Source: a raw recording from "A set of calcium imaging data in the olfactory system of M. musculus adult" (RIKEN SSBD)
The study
The authors use in vivo two-photon GCaMP imaging of olfactory sensory neurons, their axon terminals in glomeruli, and mitral/tufted cells, to compare activity during nasal airflow and during odors at several dilutions.

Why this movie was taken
It is one trial of a concentration series with ethyl hexanoate, amyl acetate and blank trials. A living, tracheotomized mouse receives artificial sniffing, one cycle per 0.6 s (inferred). The olfactory bulb is imaged; the signal is inferred to come from mitral/tufted cell dendrites in glomeruli. The indicator is GCaMP3 (brighter when calcium rises). Odor: ethyl hexanoate 1:300, inferred from the file label. Stimulus times are not recorded; onset is estimated at about 55 s and the end is unknown. Both panels show the same 501 x 24 µm strip, 0.66 µm per displayed pixel. Top: fluorescence in gray. Bottom: dF/F against the mean of 48-53 s: black no change, red +30%, yellow +80%, white +150% or more, blue -25%, cyan -50%; blurred by 4 µm, detector offset not subtracted. 198 frames, each the mean of 3 scans, 0.111 s apart, cover 48.0-69.8 s of a 73 s recording. No motion or bleaching correction.

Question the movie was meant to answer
Does calcium in the strip change during the odor trial, and if so where, when, in which direction and for how long?

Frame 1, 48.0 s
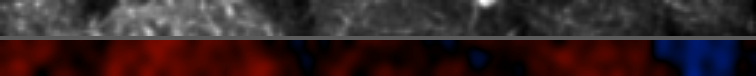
The strip crosses several glomeruli of the olfactory bulb, seen as patches of fine GCaMP3-filled neuropil separated by darker gaps; the small, very bright body in one gap may be a tufted cell soma. In the mouse, sensory neurons sharing one odorant receptor converge on a glomerulus and release glutamate onto the dendritic tufts of its mitral and tufted cells, the presumed source of this signal. Those dendrites depolarize and admit calcium, while periglomerular and other interneurons restrain both the terminals and the tufts. Airflow alone can drive this circuit, because some sensory neurons respond to mechanical stimulation, to a degree that seems to depend on their receptor (PMC13116878), so artificial sniffing should impose a rhythm before any odor. The trial asks which glomeruli ethyl hexanoate then excites or suppresses.

About 7 s before the estimated odor onset, the glomeruli are already unequal. Calcium in the brightest glomerulus, its neighbour and the dim glomerulus beyond the bright soma sits roughly 8–10% above its own 48–53 s mean, while the glomerulus near the other end of the strip is below its mean by a similar fraction. These offsets probably reflect ongoing, sniff-linked or spontaneous activity, with different glomeruli at different phases or polarities. One frame cannot separate that from slow drift, movement or noise, which weighs most on dim tissue.

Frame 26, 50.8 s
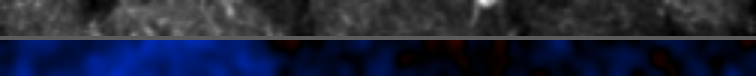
Before odor, the glomeruli keep cycling rather than holding a level. Calcium in the brightest glomerulus and its neighbour rises and falls with every sniff: peaks about 10% above the mean recur near 48.6, 49.2, 49.9 and 50.4 s, and troughs 10–15% below it near 48.3, 49.0, 49.6, 50.2 and 50.8 s. This 0.60 s spacing matches the inferred sniff and supports airflow as the driver.

The glomerulus at the far end cycles at the same rate on another schedule, with peaks of 6–10% near 48.8, 49.4 and 50.0 s. Its peak lags the bright glomerulus by about 0.2 s, a third of a cycle, so its dip at 48.0 s was a phase difference, not sustained suppression. Receptor-dependent mechanosensitivity, or local inhibition delaying its tufts, could explain the lag. The middle glomerulus is only weakly modulated, by about 3%, and the one beyond the bright soma by about 4–5%. The fine dendrites stay in place, and neighbouring glomeruli peak at different times, which uniform pulsation of the tissue would not produce.

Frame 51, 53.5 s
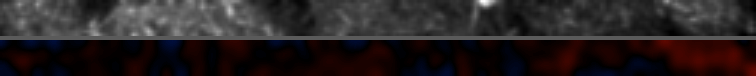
The glomeruli keep following the airflow, with no step that would signal odor arrival. Calcium in the brightest glomerulus and its neighbour completes more than four full cycles here, with peaks near 51.0, 51.6, 52.2, 52.8 and 53.4 s and troughs between them, each about 10% above or 10–15% below the mean. The regular 0.6 s spacing, beat after beat, makes the artificial sniff the likely pacemaker and leaves little room for a slower spontaneous rhythm.

The far-end glomerulus pulses just as often but about a third of a cycle later, so it is often low when the bright one is high; its peaks near 52.4 and 53.0 s reach about 8–12%. The dim glomerulus beyond the bright soma peaks a little after the bright one, most strongly near 52.2–52.3 s at about 8%. The middle glomerulus barely changes. Such staggered swings argue against a uniform brightness artifact and fit glomerulus-specific input timing, perhaps sharpened by interglomerular inhibition. The far-end rise at 53.0–53.5 s is still baseline-sized and precedes the estimated odor onset.

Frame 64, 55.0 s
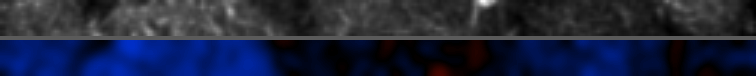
The mitral/tufted tufts are still following the airflow beat by beat, with no odor response yet. Calcium in the brightest glomerulus falls to about 15% below the mean at 53.8 s, climbs to about 8% above it by 54.0 s, drops to 13% below at 54.3 s, peaks again near 54.5–54.6 s and returns to a trough 13% below at 55.0 s. Its neighbour moves with it. Three troughs 0.6 s apart fit the inferred sniff. Averaged over the baseline beats, calcium rises in about 0.25 s and falls in about 0.35 s, as expected if a brief burst of input is followed by calcium clearance and slow GCaMP3 unbinding.

The far-end glomerulus peaks at 53.6 and 54.2–54.3 s, when the bright one is low or falling, supporting a delayed phase. The middle glomerulus stays nearly flat. Since the 55.0 s trough matches those at 53.8 and 54.3 s, it should not be read as odor suppression.

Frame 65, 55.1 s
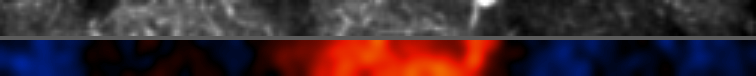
The middle glomerulus has switched on, the first change in this trial that clearly exceeds the airflow rhythm. Between 55.0 and 55.1 s, calcium in its tufts jumps from near the mean to about a third above it, across roughly 110 µm; its earlier sniff-linked swing was only about 3%. A rise this abrupt and widespread suggests a synchronous volley of glutamate from sensory axons sharing a receptor sensitive to ethyl hexanoate, with external tufted cells probably amplifying it. The bright soma and the process below it rise too, so that cell probably belongs to this glomerulus and may send its dendrite into it.

The brightest glomerulus meanwhile recovers from its trough only to about the mean, as on earlier beats at this point of the sniff, so the odor probably arrived with a sniff. Its neighbour and the far-end glomerulus stay about 5–10% below the mean, within their usual swings, so lateral suppression is not shown. The dendrites keep their places and the rise is local, which argues against movement. This glomerulus's weak airflow response evidently did not predict its odor sensitivity.

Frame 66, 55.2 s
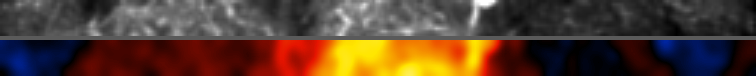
The middle glomerulus is still being driven. Calcium in its tufts climbs from about 33% to roughly 70% above the mean within one frame, with patches near 85%, so the volley did not end with the first jump. Continued sensory release during the same sniff, with recurrent excitation among its tufted cells, probably sustains the climb, though GCaMP3's slow binding would also make the signal lag the true calcium influx. The bright soma and the process below it rise alongside the tufts, strengthening the idea that they belong to this glomerulus.

The narrow, dim zone toward the brightest glomerulus also rises, from about 10% to 25–30%. Tuft edges or periglomerular processes may be recruited there, but scattered or out-of-focus light from the active glomerulus could do the same.

The brightest glomerulus reaches only about 10% above its mean, an ordinary airflow beat. Its neighbour stays about 6% below the mean, although it normally peaks together with the brightest glomerulus; one missed beat is not yet suppression. The far-end glomerulus is also slightly low, within its usual swing, so excitation remains selective.

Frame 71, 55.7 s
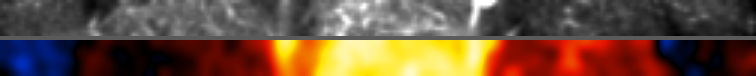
A second glomerulus now appears to join the odor response. The dim one beyond the bright soma stays near its mean until 55.5 s, edges up at 55.6 s, then reaches about 20–25% at 55.7 s across roughly 110 µm, beyond its usual 5–8% beats. That is one sniff after the middle glomerulus switched on. Its sensory neurons may need a second odor-laden breath, or its tufts may be held back at first by local inhibition. Low affinity alone is a weak explanation, because in the 1:8100 trial of this series the same glomerulus already rises about 20% on the first odor sniff.

Calcium in the middle glomerulus holds at about 85–90% from 55.3 s, then passes 100% instead of falling much between sniffs. Airflow-driven tufts show that GCaMP3 can report a fall within one sniff, so the plateau probably needs continued sensory release or recurrent excitation. A thin process beside the brightest glomerulus reaches about 75%, more than the tissue separating it from the middle glomerulus, so scattered light alone does not explain that zone.

The brightest glomerulus dips about 6% below its mean at 55.5 s and recovers, still following airflow. Its neighbour stays 8–15% low throughout, missing its usual rebound, a first hint of suppression.

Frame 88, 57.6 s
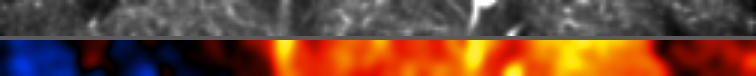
The odor response is changing hands: the middle glomerulus fades while the one beyond the bright soma keeps recruiting. Calcium in the middle tufts falls from about 105% above the mean at 55.7 s to roughly 40–45% by 57.6 s, with sniff-timed rebounds near 56.4 and 57.0 s. The second glomerulus pulses with every breath and each pulse is larger, about 32% at 55.9 s, 46% at 56.5 s, 51% at 57.1 s and 61% at 57.6 s, with lows of 17–26% between. Because it is still growing, loss of odor is an unlikely cause of the fade; receptor adaptation, synaptic depression or presynaptic GABA-B inhibition are likelier. The far-end glomerulus now pulses with the second one, but only to about 10–16%.

The brightest glomerulus still follows the sniffs, with troughs near 56.1, 56.7 and 57.3 s, but its peaks only approach the mean and its deepest trough nears 20% below. Its neighbour stays 11–19% low. Both fit suppression in glomeruli next to the active ones. Lateral inhibition could cause it, but so could reduced sensory release: elsewhere, suppressed calcium in these cells nearly always came with less glutamate input (PMC8059884).

The process below the soma still reaches about 85% as the middle tufts decline, and it pulses with the sniffs, so input to it continues.

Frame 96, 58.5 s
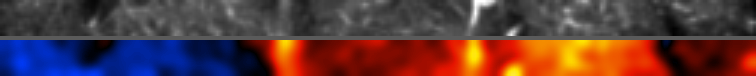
The two odor-driven glomeruli are diverging further. Calcium in the middle tufts runs down from about 43% above the mean to roughly 20%, with only a slight rebound at 58.1 s, so each new sniff restores less than the last. The glomerulus beyond the bright soma keeps growing: it sinks from about 64% to 40% between breaths at 58.0–58.1 s, then reaches about 74% at 58.3 s, higher than the pulse before. That larger rebound suggests odor is still arriving, so the middle glomerulus's fade probably reflects its own adaptation, synaptic depression or feedback inhibition. The far-end glomerulus pulses with the second one and edges up to about 20%.

The brightest glomerulus turns upward at 58.1 s, about a frame before the second and far-end glomeruli, fitting staggered sniff phases. Its peak at 58.2 s slightly exceeds the mean, weakening the suggestion that its peaks were suppressed; its neighbour stays about 12–17% low.

The bright soma dims along with the middle tufts, so it seems to follow that glomerulus. The process below it holds near 70–80% and the one beside the brightest glomerulus near 50–65%, both still pulsing with the breath, which suggests separate neurites that remain driven rather than slowly clearing calcium.

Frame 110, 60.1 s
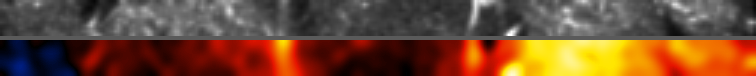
A third glomerulus now responds strongly, and its tufts are driven breath by breath. In the far-end glomerulus, which had been pulsing weakly with the second one, calcium peaks at about 28–33% near 58.9–59.0 s, 46% at 59.5 s and 50% at 60.1 s, with lows of 14–21% between. The 0.6 s spacing matches the sniff, and these peaks far exceed its earlier airflow swings. They also come earlier in the cycle than before odor, about 0.13 s after the brightest glomerulus instead of 0.2 s, as expected if odor-driven input arrives at a different phase from airflow-driven input.

The glomerulus beyond the bright soma pulses with it, reaching about 85% at both moments and falling to about 50% between. Odorant accumulating in the mucosa, or release from inhibition as the middle tufts fade to about 8%, could explain such late recruitment.

The brightest glomerulus peaks at 59.4 and 59.9–60.1 s, about 12–15% above its mean and ahead of those two, but still dips just below the mean at 59.7 s, so its airflow response is intact; its neighbour stays about 5–15% low. The dendrites keep their places, and the bright soma is still there but has dimmed to its resting level with the middle tufts.

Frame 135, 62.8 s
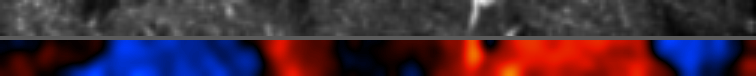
The odor response is now collapsing, and the far-end glomerulus shuts off first. Calcium in its tufts dips between breaths at 60.4 s, fires once more to about 50% above the mean at 60.6–60.7 s, then reaches only about 20% at 61.3 s, nears the mean at 61.6 s and sits 8–14% below it from 61.9 s. The glomerulus beyond the bright soma fades more slowly and still in pulses, with peaks of about 86% at 60.1 s, 82% at 60.7 s, 73% at 61.3 s and 49% at 62.5 s. Because both late responders now decline together, odor has probably left the nose, although shared inhibition or adaptation could contribute. Residual odorant may prolong the second response.

The neighbour of the brightest glomerulus, low since odor onset, returns to its mean by 61.2 s and reaches about 11% above it at 62.4 s. Its dendrites stay in place, so an odor-linked suppression, now lifting, is more likely than drift.

The brightest glomerulus moves the opposite way. It peaks at 15–19% above its mean until 61.2 s, then falls, with a trough 19% below at 62.7 s and its 62.3 s peak no longer reaching the mean. With the far-end undershoot, this could be post-odor suppression. The middle tufts stay near their mean.

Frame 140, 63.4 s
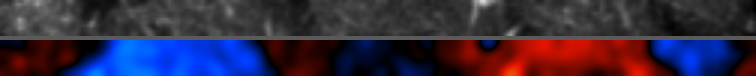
The brightest glomerulus is now held down across a whole sniff, so its drop at 62.8 s was not just a sniff minimum. Calcium in its tufts eases only to about 13–16% below the mean at 62.9–63.0 s, then sinks to about 25% below by 63.3–63.4 s. Its neighbour still answers the breath, reaching about 16% at 63.0 s and relaxing to 3–6%, so airflow has not stopped and uniform dimming is unlikely. Local inhibition or weakened sensory release probably removes ongoing excitation from the brightest tufts.

The glomerulus beyond the bright soma pulses to about 40% at 63.0 s, then falls to 20%, suggesting that sniff-timed input rides on a fading response. The far-end glomerulus stays about 13–14% low with little rebound, which strengthens its undershoot.

The processes below the soma and beside the brightest glomerulus finally fall, from about 40% and 25% to 13% and 5% within 0.6 s. A fall this quick after seven seconds of raised calcium means that slow clearance did not hold them up; their cells were probably driven until the odor waned. The middle tufts slip from just above to just below their mean.

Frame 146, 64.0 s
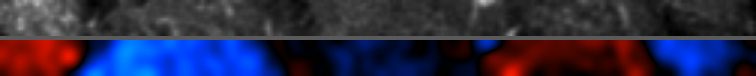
The two adjacent glomeruli now handle the same airflow very differently. In the brightest glomerulus's neighbour, at the strip's end, calcium climbs from about 6% to 27–29% above the mean by 63.6–63.7 s, falls to 8% at 63.9 s and turns up again at 64.0 s. That is one sniff, with a higher peak than the 16% of the previous breath. Release from odor-evoked suppression, perhaps with rebound excitability, could enlarge its response.

The glomerulus named brightest at baseline is now dimmer than this neighbour. It stays 22–30% below its mean, easing only slightly at 63.5–63.6 s, so its tufts probably receive weak sensory input or strong local inhibition. Dendrites keep their places, and the pulse reverses too quickly for drift, although a change in depth could still contribute to the steady offsets.

The glomerulus beyond the bright soma peaks near 26% at 63.7 s, well below its last pulse, and drops to about 9%: residual odor drive is running out. The far-end glomerulus remains about 15% low without a clear rebound, and the middle tufts sit marginally below their mean.

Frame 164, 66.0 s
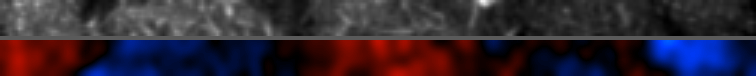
The middle glomerulus, silent since its odor response faded, is becoming active again. Calcium in its tufts sits about 3–6% below the mean through 65.3 s, ticks up to 3% above it at 65.5 s, relaxes, and then reaches about 13% above it at 66.0 s across most of its width, with its fine dendrites in place. These two small rises are one sniff apart and the second already exceeds its 3% pre-odor swing. The glomerulus beyond the bright soma has fallen to its mean by then, so a second odor delivery that drives both is not evident. A spontaneous external tufted cell burst, or recovery from adaptation that unmasks residual odor, could explain this; one clear pulse cannot show whether it lasts.

The brightest glomerulus is escaping its suppression breath by breath: its tufts peak near 64.2, 64.8, 65.4 and 66.0 s, from about 22% below the mean to 6% below. Its neighbour peaks at the same times, but its peaks shrink from about 29% to 15% while its lows stay at 2–9%, so its enhancement is fading. This shared timing and opposite trend suggest that inhibition or loss of input is lifting from the brightest tufts. The far-end glomerulus alone stays about 17% low.

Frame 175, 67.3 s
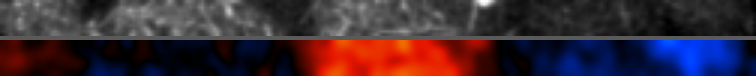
The middle glomerulus is firing again with the breath, and each pulse is larger than the last. Calcium in its tufts slips from about 13% above the mean to 3% by 66.4–66.5 s, rebounds to 25% at 66.7 s, falls to 10% at 67.0 s and reaches roughly 35% at 67.3 s. This repetition makes an isolated spontaneous burst unlikely. The tufts barely followed airflow before odor, so sniffing alone does not explain the pulses. Residual odor may drive them as the sensory neurons recover from adaptation or depolarization block. A rebound in excitability or a weaker second odor delivery remains possible.

The brightest glomerulus peaks near 66.6 s, about a frame before the middle one, and returns to its mean at 67.3 s, so its suppression now lifts at sniff peaks. The glomerulus beyond the bright soma drifts about 7% low and the far-end one stays about 18% low, keeping the reactivation selective.

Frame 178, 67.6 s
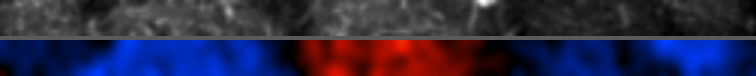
The tufts are in the falling phase of a sniff, and the glomeruli let go in sequence. Calcium in the brightest glomerulus drops first, from its mean at 67.3 s to about 8% below by 67.4 s and 18% below by 67.6 s. Its neighbour falls from about 7% above its mean to 6% below. The middle tufts hold near 35% through 67.4 s, then halve to about 18%, so their lag of about one frame persists.

The middle glomerulus's fall confirms that its renewed activity is pulsed, with input weakening between breaths. So fast a decay shows that GCaMP3 can follow this glomerulus from sniff to sniff, supporting sustained sensory release or recurrent excitation as the source of its plateau just after odor onset.

The brightest tufts' decline shows that their return to the mean was only a sniff peak. The far-end glomerulus remains about 15–19% low and the one beyond the bright soma about 7% low, with no clear sniff response, so neither has rejoined the middle glomerulus.

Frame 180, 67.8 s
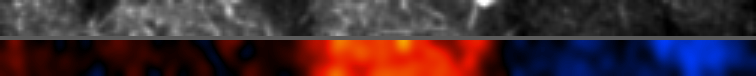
A new sniff reaches the strip, and the glomeruli answer in the same order in which they let go. Calcium in the brightest glomerulus climbs first, from about 18% below its mean to within 4% of it at 67.7 s, then slightly above at 67.8 s. Its neighbour is already about 4% above its mean at 67.7 s. The middle tufts barely move at first, then jump from about 21% to 36%, with spots near 50%, so their one-frame lag holds on the rise as well. Later arrival of input or slower local recruitment could explain it.

The middle pulse already matches the one at 67.3 s and may still be rising, so its reactivation persists. The brightest tufts now just exceed their mean, suggesting that suppression continues to lift.

The process below the soma rises with the middle tufts to about 26%, and the soma brightens too, supporting the idea that this cell belongs to that glomerulus. The glomerulus beyond the soma stays about 6–7% low and the far-end one about 17% low, without a clear sniff response.

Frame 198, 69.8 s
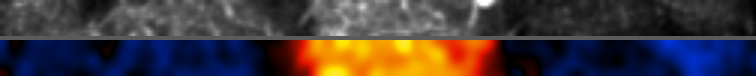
The middle glomerulus has strengthened over successive breaths, and its activity no longer falls as far between them. Calcium in its tufts peaks near 44% above the mean at 67.9 s, 53% at 68.5 s and about 65% at both 69.1 and 69.7 s, with spots above 80%, while the intervening lows rise from about 23% at 68.2 s to 31% at 68.8 s and 39% at 69.4 s. Growing peaks on a rising floor suggest that each volley adds to calcium left by the last; the two equal last peaks hint at a ceiling. Recovery from adaptation or depolarization block could let residual odor drive this glomerulus. A post-odor rebound remains possible; a full second delivery is less likely, because the two late responders stay silent, the far-end one still about 17% low.

The process below the soma rises and falls with these tufts and the soma brightens with them, strengthening their assignment there. The brightest glomerulus swings from about 3% above its mean to 15–18% below it on every breath. That is close to its pre-odor amplitude around a slightly lower level, so its airflow response has largely recovered. The reactivation has not ended by 69.8 s.

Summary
In each glomerulus, sensory axons sharing one receptor release glutamate onto mitral/tufted tufts, which admit calcium, while interneurons restrain them. Before odor (48–55.0 s), airflow drove small 0.6 s swings, about ±11% in the brightest glomerulus, with the far-end one lagging by 0.2 s. At 55.1 s the middle glomerulus switched on, held near 85–105% until 55.7 s, then faded to within 10% of baseline by about 60 s. The glomerulus beyond the bright soma joined one sniff later at 55.7 s; the far-end one pulsed weakly with it from about 56.5 s and strongly from about 59 s. Both peaked with the breath at 60.1 s, near 85% and 50%. They declined by 62–64 s, and the far-end and brightest glomeruli then sank about 15% and 30% below baseline. From 65.5–66.0 s the middle glomerulus fired again in pulses that grew to about 65%.

The tissue stayed in place within about 0.7 µm throughout. The bright soma's dimming and brightening followed the middle glomerulus, so it probably belongs there. The thin processes kept pulsing and then fell within 0.6 s near 63 s, so they were driven, not slowly clearing calcium.

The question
Yes. Calcium rises in the middle glomerulus (55.1 to about 60 s, and again from about 66 s to at least 69.8 s), in the one beyond the soma (55.7 to about 64–65 s) and in the far-end one (weakly from 56.5 s, strongly from about 59 to 61.5 s). It falls in the brightest glomerulus's neighbour (55.1–61 s), in the far-end one (61.9–69.8 s) and in the brightest (about 62–66 s, then largely recovering).

The blank trial of this series shows only the airflow rhythm in the middle and second glomeruli, so their responses depend on odor. The neighbour's decrease repeats at 1:900 and 1:8100 and is absent in the blank. The far-end glomerulus also fell 10–16% during 55–62 s of the blank, so some of its decreases may not need odor, but its lasting low after 62 s recurs in every odor trial examined. Odor timing is unrecorded; the 61–62 s turnover here and at 1:8100 and in the amyl acetate trial suggests that delivery ended around then. Percentages are lower bounds where detector offset adds to the baseline. Depth changes cannot be excluded, and suppression may reflect reduced sensory input rather than lateral inhibition, as glutamate imaging found elsewhere (PMC8059884).

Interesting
1. The middle glomerulus responds first, fades while others grow, then revives. All four odor trials examined show a late revival and the blank does not. The fade is faster at 1:300 than at 1:900 or 1:8100, as if strong input drives adaptation or depolarization block that lifts when odor thins; stronger adaptation at higher concentration is known for this synapse (PMC8059884). A post-odor rebound is also possible. Confidence is high for the pattern and low for the mechanism. Image the axon terminals across dilutions with odor timing recorded by photoionization detector.

2. Odor changes the sniff phase. Before odor the far-end glomerulus peaks 0.2 s after the brightest; during odor its peaks come about 0.1 s earlier, in step with the second glomerulus. The same advance appears at 1:900 and 1:8100 but not in the blank. Odor-driven and airflow-driven input may arrive at different phases. Confidence is moderate, limited by 0.11 s sampling. Record airflow, scan faster and block GABA receptors.

3. Airflow response does not predict odor response: the middle glomerulus barely followed airflow yet responded strongly, while the brightest did the reverse. Mechanosensitivity and odor affinity may vary independently between receptors. Confidence is moderate here, because the pattern repeats at three dilutions of one odor, and low in general. Compare many glomeruli in blank and odor trials.

